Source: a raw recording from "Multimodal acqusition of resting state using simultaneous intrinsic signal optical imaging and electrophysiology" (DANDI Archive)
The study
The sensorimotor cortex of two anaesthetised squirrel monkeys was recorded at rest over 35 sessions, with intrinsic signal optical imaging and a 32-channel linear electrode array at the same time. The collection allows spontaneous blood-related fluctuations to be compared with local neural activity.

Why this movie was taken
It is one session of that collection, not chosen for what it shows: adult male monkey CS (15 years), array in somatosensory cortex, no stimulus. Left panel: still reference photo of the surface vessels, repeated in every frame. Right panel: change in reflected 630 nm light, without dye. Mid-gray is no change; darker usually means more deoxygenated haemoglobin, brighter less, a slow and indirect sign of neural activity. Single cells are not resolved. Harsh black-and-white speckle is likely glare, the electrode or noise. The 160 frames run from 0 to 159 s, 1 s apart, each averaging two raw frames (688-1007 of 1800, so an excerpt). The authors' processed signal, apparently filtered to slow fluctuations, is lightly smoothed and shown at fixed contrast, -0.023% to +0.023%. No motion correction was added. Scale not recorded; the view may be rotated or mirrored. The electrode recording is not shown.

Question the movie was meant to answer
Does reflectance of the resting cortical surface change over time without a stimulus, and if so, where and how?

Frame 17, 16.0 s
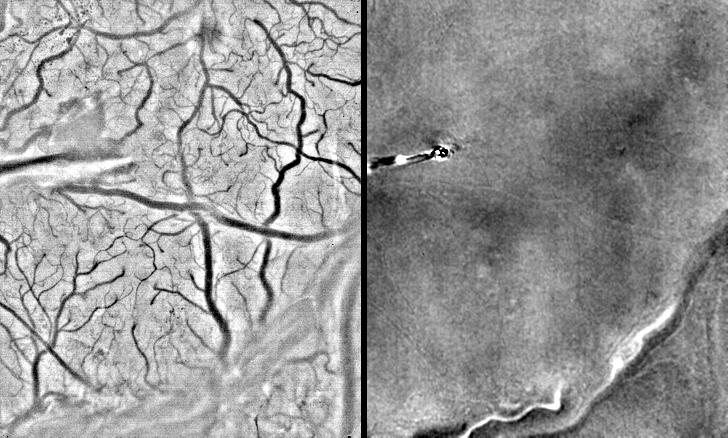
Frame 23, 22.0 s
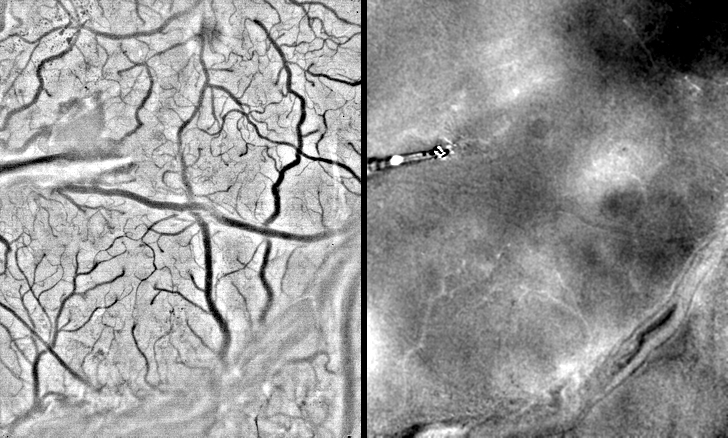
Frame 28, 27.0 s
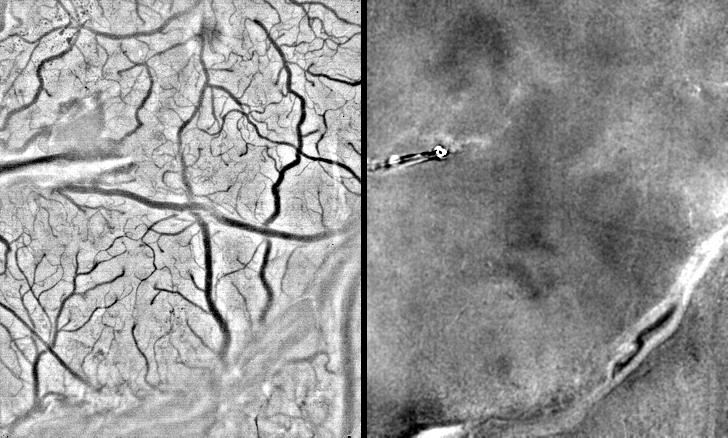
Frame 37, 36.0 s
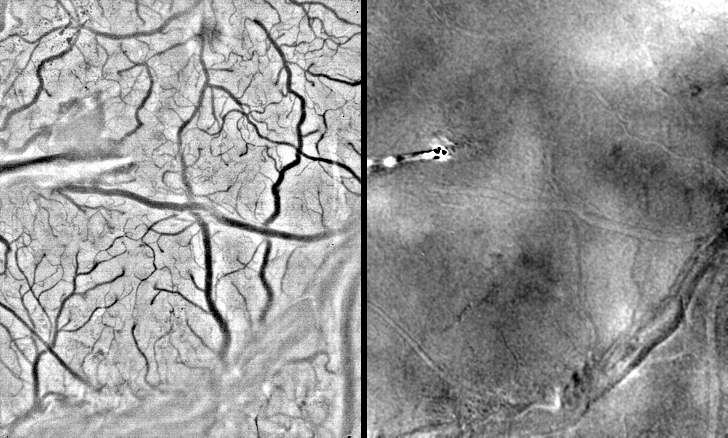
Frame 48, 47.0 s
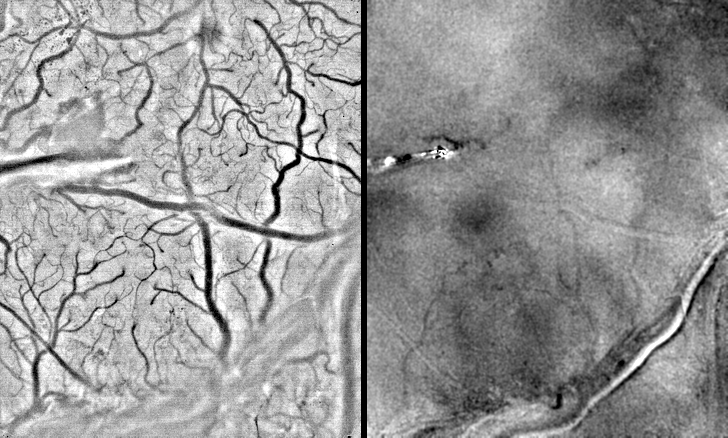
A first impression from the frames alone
A fixed microdomain that repeatedly opposes its surround, in either sign. Seen: the same small place stands out against a partial or complete ring more than once. It is dark beside or inside brighter tissue at 18-22 s and 113-119 s, and bright with a dark arc or neighbouring dark foci at 31 s and 133-136 s. It stays a distinct bright spot near 140 s. The notes treated the 22 s and 115-118 s appearances separately and missed the reversed version. Inference: a small vascular or functional unit, such as one penetrating-vessel territory or one somatosensory patch, may lag or oppose its surround. A lag in one spot would give either polarity depending on phase. Mean removal over the whole field cannot easily create centre-surround structure this small, although spatial high-pass filtering, if the authors used it, could.

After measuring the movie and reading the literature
A tiny cortical patch partly out of step
In one recording of a resting, anaesthetised monkey, a tiny fixed patch of brain surface several times went darker or brighter than the tissue all round it, and a weaker, similar patch appears near the same place in the one other recording that could be checked.

Blood-related signals at the resting cortical surface drift in broad patches, so neighbouring points usually darken and brighten together. The tests that would give the cause, namely electrode signals, touch mapping and vessel imaging, could not be run here.

What is seen is one small round place, in tissue just above a crossing vessel, that does not quite follow its neighbours. It is darker than every side of its ring at 20 and 115-118 s, and brighter than every side at 31-34, 43 and 142-143 s: 12 of 160 frames. Its centre stays within about one radius, and its centre-minus-ring amplitude is at the 99.9th percentile of the usable field.

'Opposes' is too strong. The spot correlates with its ring at about 0.8 and differs in sign in 19% of frames. Nor is it one of a kind: 66 places show complete-ring contrast of both signs at some moment. This spot is the strongest of them, but not the most frequent.

The suggestion of a lagging unit fails in this movie. The spot is at most about 1 s late, and a lag filter on the ring predicts it far worse than typical sites, 0.38 against a median 0.90. Motion correlates with the residual at -0.38 and +0.33, but explains little fine structure and does not give a filled disc.

One other session could be tested. Vessels of rec_16217858 align with this movie, and a compact spot, dark at some times and bright at others, sits about eight main-movie pixels from the predicted place. The evidence is moderate: percentile 4.6% after matching the search window, 14% at the exact pixel, and a lag-filter score of 0.70 that is low but not extreme. Centre-ring maps as a whole do not repeat (r 0.05). The distant map sharing the spot's private signal does resemble its counterpart (r 0.39, reached by 2.4% of random sites).

Could the movie's making have produced it? Frame pairs were averaged, lightly smoothed and band-limited, and this is a 160 s excerpt. Those steps shape timing, and short excerpts favour chance, but none selects one small place. Unrecorded spatial filtering could deepen the surround.

I conclude that a nearly fixed haemodynamic microdomain is present in this movie and probably persists in a second session of this animal. Functional patch (about 45%) and penetrating-vessel territory (about 37%) are not separated. The record reports nothing of the kind. The nearest paper opened, PMC10622145, shows stable task-evoked patches, and an unopened 2022 paper may already cover resting structure at this scale.

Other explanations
1. Single penetrating-vessel territory (about 37%). For: round, small, similar place in two sessions. Against: no distinct vessel visible at its centre, only fine branches; residual barely follows the winding vessel (|r| <= 0.16), which does not test a vessel beneath the surface. Not excluded. 2. Pure lag of the shared signal (about 5%): lag and lag-filter tests came out against it in this movie. 3. Motion or glare (about 5%): residual correlates -0.38 and +0.33 with fitted shift terms, a measurement against my reading; the shift fit explains only 10% of fine structure and a filled blob away from vessel edges is not a shift pattern. 4. Chance selection or processing (about 8%): 66 both-sign maxima exist, and the spot was picked by eye before testing. The field mean is nearly constant after the opening frames, consistent with mean removal, which cannot make one local spot; unrecorded spatial filtering could exaggerate a surround but would not favour this place in two sessions.

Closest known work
Nearest that I opened: PMC10622145 (passages): intrinsic imaging in macaque M1/PMd, activity concentrated in small patches stable across conditions, and a statement that the early signal reports organisation and connectivity at columnar resolution. Same: small patches in intrinsic reflectance. Differs: awake, task-evoked, motor cortex, darkening. Left as new: one resting patch in a somatosensory-session field of an anaesthetised squirrel monkey, contrasting with its ring in both signs. Not opened: Card and Gharbawie 2022, 'Cortical connectivity is embedded in resting state at columnar resolution', not in the open collection, known only from title and citation; it may remove that novelty. PMC9048976 (passages opened): single-vessel responses in cat visual cortex, relevant to rival 1, but evoked. PMC10423917 (listing only): decoupled spontaneous haemodynamic and neural signals, mice. PMC5041163 (listing only): touch-evoked intrinsic imaging of squirrel monkey areas 3b and 1.

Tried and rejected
First cross-session registration (scale 0.8-1.2) gave a wrong place; vessel landmarks showed a scale near 0.6 and it was redone. A SIFT attempt failed for lack of the routine. The whole centre-ring correlation map does not repeat between sessions (r 0.05), so no claim is made for microdomains in general. In a check the winding vessel looked opposite to the spot; measured correlation was negligible. Not run: all 1800 raw frames, spatial-surrogate fields, electrode signals.

